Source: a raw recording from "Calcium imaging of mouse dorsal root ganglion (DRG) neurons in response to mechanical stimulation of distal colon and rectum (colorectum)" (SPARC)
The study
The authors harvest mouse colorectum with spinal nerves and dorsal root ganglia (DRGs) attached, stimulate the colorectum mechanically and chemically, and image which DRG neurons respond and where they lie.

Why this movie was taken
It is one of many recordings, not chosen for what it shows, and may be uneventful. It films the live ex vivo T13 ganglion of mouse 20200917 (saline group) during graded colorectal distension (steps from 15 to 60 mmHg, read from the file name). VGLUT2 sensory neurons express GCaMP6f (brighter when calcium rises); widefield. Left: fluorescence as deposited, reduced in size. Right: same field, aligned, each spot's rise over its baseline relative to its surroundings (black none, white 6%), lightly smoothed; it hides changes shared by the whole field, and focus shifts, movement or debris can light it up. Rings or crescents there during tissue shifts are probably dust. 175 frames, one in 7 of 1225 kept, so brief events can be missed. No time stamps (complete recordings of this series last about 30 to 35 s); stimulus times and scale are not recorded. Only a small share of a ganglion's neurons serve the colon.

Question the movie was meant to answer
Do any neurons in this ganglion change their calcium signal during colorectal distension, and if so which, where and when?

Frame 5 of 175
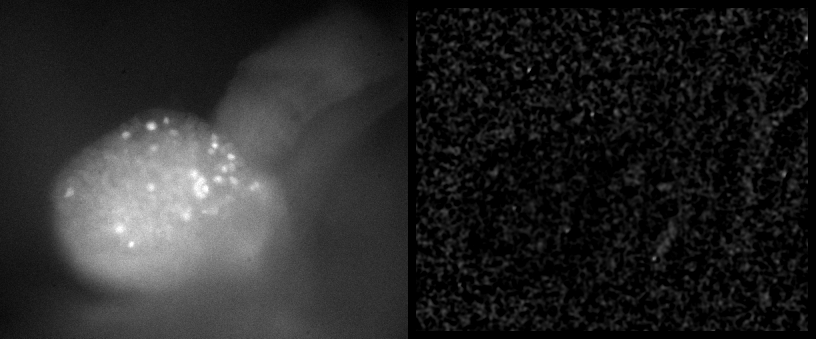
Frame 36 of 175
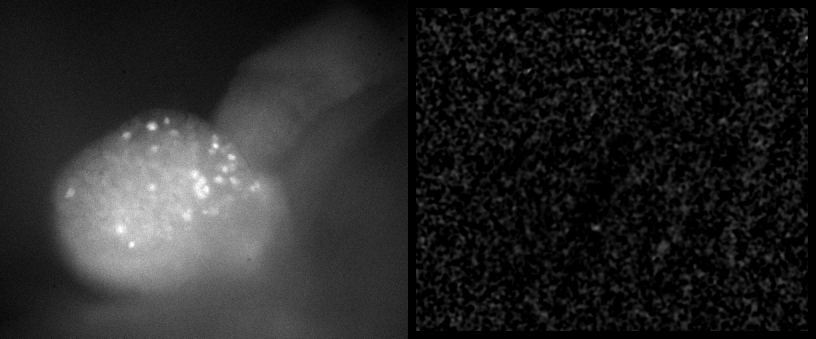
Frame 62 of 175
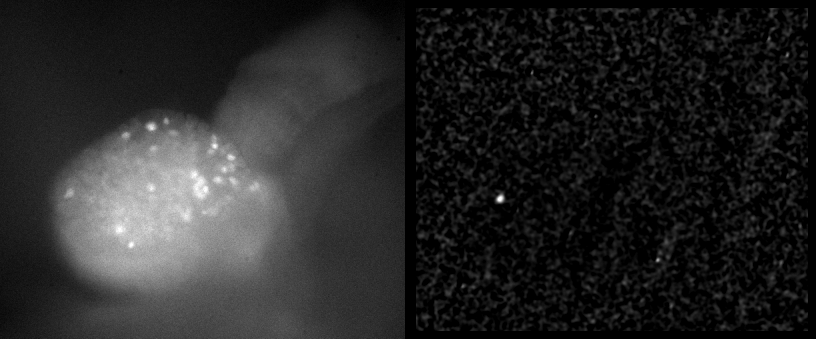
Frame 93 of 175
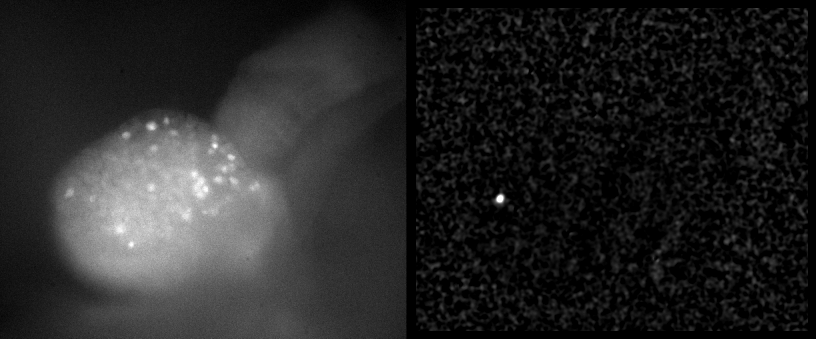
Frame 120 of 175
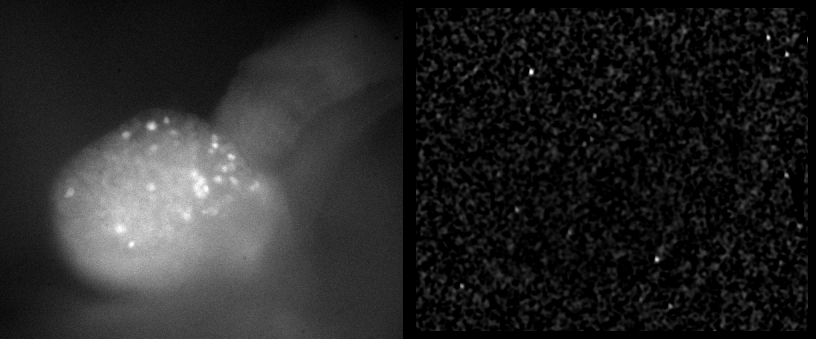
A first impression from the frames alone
Inverted response: long bouts in the first three ganglion shifts, near-silence in the fourth and largest. The kymograph shows high calcium over about frames 15-33, 38-57 plus 59-66, and 79-103, with no gradual decline in total duration. In the fourth shift (about 105-130) there is only one short transient at 113-119, about 1.5 s after onset. A simple stretch encoder should respond most to the strongest step. The collapse is abrupt, which suits a threshold-like failure (spike inactivation, conduction block at the axon branch or soma, or compression of the ending at high wall tension) at least as well as smooth adaptation. The notes report the same loss in a second recording of this ganglion. That the shifts mark ascending pressure steps is inference.

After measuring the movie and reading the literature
Gut-sensing neuron nearly silent at largest bowel stretch
One nerve cell in a mouse ganglion fired through the first three tissue shifts of a bowel-stretch test but almost stopped in the fourth and largest; a repeat run of the same cell faded one step earlier, which hints at fatigue rather than a fixed pressure limit, though the cause is untested.

What could not be tested comes first. There is no pressure log, the steps come in one order, and only one cell was available, so the cause of the silence stays open.

What is seen is solid for that cell. In the T13 ganglion a dim neuron is active through three tissue shifts and nearly silent in the fourth, the largest (4.55 px against 1.84, 2.47 and 1.55). Its mean calcium rise was 5.8, 8.7, 7.4 and 2.4% in the unclipped panel. The drop survives 12 of 12 choices of mask and decay constant. Four of four static neighbours keep their contrast, and one near-normal transient remains at frame 114, so focus, alignment and bleaching do not explain it. The display panel clips in this cell and was not used. Keeping one frame in seven cannot hide a sustained bout, since single transients outlast several kept frames, but events below about 2.5% could be missed: inside Lyr2's fourth shift, injected 3.5% events are always found and 2.5% events in two thirds of trials.

The same cell was filmed in a second run, Lyr2. The same dust (11 of 12 spots) with different later firing makes it a separate run on one camera. Shift 4 was silent again, so the result is 2 of 2 runs, 1 cell, 1 mouse. But Lyr2 already faded in shift 3: 4.3, 5.9, 2.2 and 0.4%, although that shift was no larger than its first. A failure that comes one step earlier in one run, while displacements match, leans towards rundown from preceding activity (about 50%) over a threshold set by tension alone (about 25% with mixtures).

Evidence against rundown is real. Firing grows within several shifts, for example 3.1 to 8.5% across shift 1 and 5.8 to 9.0% across shift 3, which simple adaptation would not produce. The main movie shows no decline before its abrupt drop. Event times are not significantly shared between runs overall (p=0.14), and one event follows release, so coupling to the stimulus is loose. Displacement does not rise in step order; ascending 15-60 mmHg is inferred from the published 5-s protocol.

Rundown of colonic splanchnic responses on repeated distension is known (PMC4220011), as is fast adaptation of splanchnic afferents (PMC6288476). What is left as new is a single-soma example on a scale of seconds. The source paper's classes, as read, do not include a neuron that answers three steps and drops the last; its trace figure was not available. Four of the five other movies opened cannot test the claim. The practical value is a caution, from one cell, that a fixed ascending series confounds stimulus strength with firing history.

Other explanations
1. Tension-dependent failure at the strongest step (ending compression, spike inactivation, conduction block), alone or added to rundown: about 25%. For: abrupt loss at the largest displacement; shift 4 lowest in 2 of 2 runs; within-shift growth argues against plain adaptation. Against: Lyr2 already fails in its small third shift; one near-normal transient occurs in shift 4 of the main movie. Soma block versus ending failure cannot be told apart.
2. Changed mechanics at the colon (muscle relaxation, leak, different local strain): about 15%. For: slow return over frames 130-150, displacement not in step order. Against: steady plateau in shift 4.
3. Bursty firing loosely tied to the stimulus: about 7%. For: firing at frame 99 after release and at 39 just before the visible shift; event times are not significantly shared between runs overall (10 of 12 coincide, expected 8.2, p=0.14); only shift 1 shows correlated timing (r=0.58). Against: silence before shift 1 and after shift 4; same broad bout pattern twice.
4. Artefact (alignment, focus, bleaching, clipping, excerpting): about 3%; see controls.
Lyr2 as a simultaneous second plane: strongly disfavoured. 11 of 12 dust-like hot spots coincide, so the same sensor; global flicker is not positively correlated at lag 0 (-0.48); no Lyr2 counterpart of the frame-114 transient. The shift-1 timing correlation is the one measurement that leans the other way.

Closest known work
Nearest: PMC4220011 (opened by keyword): mouse colonic splanchnic nerve, peak responses shrink over the first repeats of 80 mmHg distension, and continue to shrink without NaV1.9. Same: organ, pathway, loss on repetition. Differs: whole-nerve, same pressure, 1-min distensions about 10 min apart. Left as new: only a single-soma example of near-complete loss within a series of steps seconds apart.
PMC6288476 (opened by keyword): review; splanchnic muscular afferents adapt faster than pelvic, mesenteric often rapidly adapting; within-stimulus adaptation.
PMC6513768 (opened in part): same lab, same 5-s steps and four classes; no falling-response class in passages read.
PMC7991386 (opened): source method paper.
PMC3791392 (opened by keyword): rectal endings discharge throughout maintained stretch; pelvic, a contrast.
PMC10501318 (opened by keyword): sacral ganglion imaging, 100-200 mmHg balloon; different design.
PMC9847955 (abstract only): filtering at the ganglion branch point; bears on the conduction rival only.

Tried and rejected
Whole-frame registration: left panel already aligned, so border used. First ganglion tracking failed on a library argument; redone in a check. Right-panel trace: clipped. Simultaneous-plane reading of Lyr2: disfavoured. Ordering the two runs by bleaching: not possible, backgrounds differ. A second responder in shift 4 as proof that the step was effective: none evident in the variance map.
20200907 L1 as a control of firing at large movement: withdrawn as a clean control. A neuron there rises about 23% around the larger movement and a compact soma lights up, but it is also active before and after, and field brightness falls from about 95 to 75, so focus or movement may contribute.
Searches on endings and NaV1.6, T-junction, high-intensity block and pressure saturation found no matching colonic result; this is a limited search of open papers.

